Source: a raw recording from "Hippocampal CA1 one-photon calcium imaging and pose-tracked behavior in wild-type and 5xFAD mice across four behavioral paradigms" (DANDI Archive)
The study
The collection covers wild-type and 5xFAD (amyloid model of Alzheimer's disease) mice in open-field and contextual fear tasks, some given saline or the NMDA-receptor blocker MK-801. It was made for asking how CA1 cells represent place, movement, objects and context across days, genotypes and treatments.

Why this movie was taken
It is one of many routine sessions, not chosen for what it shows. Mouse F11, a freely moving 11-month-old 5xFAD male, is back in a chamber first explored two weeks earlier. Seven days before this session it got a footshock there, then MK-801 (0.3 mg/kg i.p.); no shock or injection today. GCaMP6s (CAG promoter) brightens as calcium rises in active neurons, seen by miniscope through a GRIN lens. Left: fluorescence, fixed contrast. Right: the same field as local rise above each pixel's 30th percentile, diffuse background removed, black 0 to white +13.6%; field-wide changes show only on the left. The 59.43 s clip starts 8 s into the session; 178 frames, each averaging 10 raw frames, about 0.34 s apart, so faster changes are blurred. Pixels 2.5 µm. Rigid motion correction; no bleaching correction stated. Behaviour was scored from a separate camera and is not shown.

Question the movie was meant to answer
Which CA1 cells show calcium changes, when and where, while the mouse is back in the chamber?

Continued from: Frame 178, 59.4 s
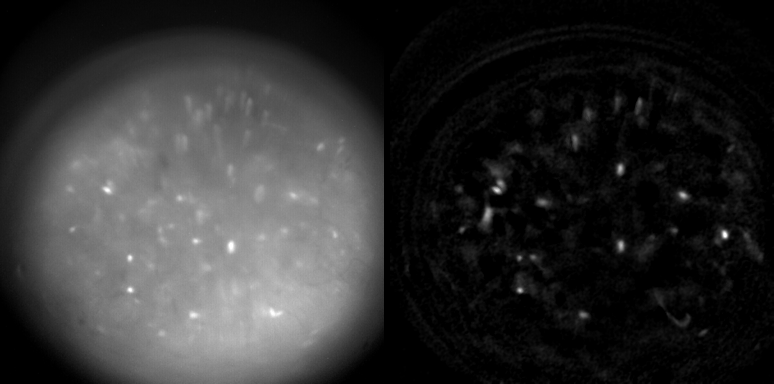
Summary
CA1 cells combine entorhinal and CA3 input under local inhibition, so only a few fire strongly at once. Spike bursts raise calcium quickly, and GCaMP6s then fades over a second or more.

Activity was widespread at 0.0 s and changed hands continually. The large oval cell stayed bright early, then declined to near baseline by 33.9 s. A group below and left of centre held from about 15 to 23.5 s, and the broad, tailed marginal cell from about 16 to 32.6 s. The central cell burst repeatedly (17.8, 21.5, 28.9, 41.0 s), and the leftmost soma at 41.0, 50.0 and 57.1 s. Marginal neighbours took turns rather than firing as a block.

Broad rises near 2.0, 5.4, 11.1, 16.8, 27.9, 41.3, 49 and 51.0 s overlay this turnover. By the authors' video scoring the mouse froze for about three quarters of the clip, and these rises fell within or just after breaks in freezing. Movement- or arousal-related input could drive them; blood volume or axial movement could add to the background, but sideways displacement was negligible. Smaller rises (23.8, 37.3, 53-54, 57 s) came during freezing. Active cells were fewest near 39 s, late in the longest freezing bout.

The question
The movie answers this partly. It clearly shows that dozens of scattered cells change calcium at different times. The most secure are the tailed marginal cell (26.2 s), the central cell (28.9-31.2 s), the cell below the leftmost soma (12.8-13.4 s) and the leftmost soma (57.1-58.4 s), because their time courses depart from the background. Responses during broad rises are less secure, especially in bodies always bright in raw fluorescence, as are the right-edge branches. The display ceiling hides changes in the brightest cells, and 0.34 s averaging blurs onsets. Overall activity was higher when the mouse moved, yet single cells also fired during freezing. Without position tracking or matched groups, no response can be tied to place, shock memory, amyloid or MK-801.

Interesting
1. A narrow marginal profile and one cell below its tip brighten together at 9.1, 11.1, 40.0 and 51.4 s. They may be a dendrite and its soma, or cells sharing input. The pairing is moderately secure: at 9.1 s there is no broad rise, and the two still covary with the background removed, whereas the small bright cell next door does not. Full-rate traces with neuropil regressed out, plus two-photon stacks, would test this.

2. Feathery networks appear at 41.3, 50.7 and 57.1 s, each with a burst of the leftmost soma, and fade before it. Bursts probably carry calcium into its dendrites, with some neighbouring neuropil. Confidence is moderate; the first also coincides with a central-cell burst. Sparse labelling and volumetric imaging could trace the branches.

3. Active cells become fewer after the opening seconds as the mouse moves less. A wild-type, saline-treated mouse, also filmed from 8 s, shows a similar decline, whereas two other clips from fear tests show activity climbing again when the mouse starts moving late. Amyloid or MK-801 is therefore not needed to explain it. Activity also shrinks from one freezing bout to later ones, so waning arousal, bleaching or the baseline choice may add to immobility. Confidence is low to moderate. Event rates across the session, aligned to behaviour and compared across groups, would test it.

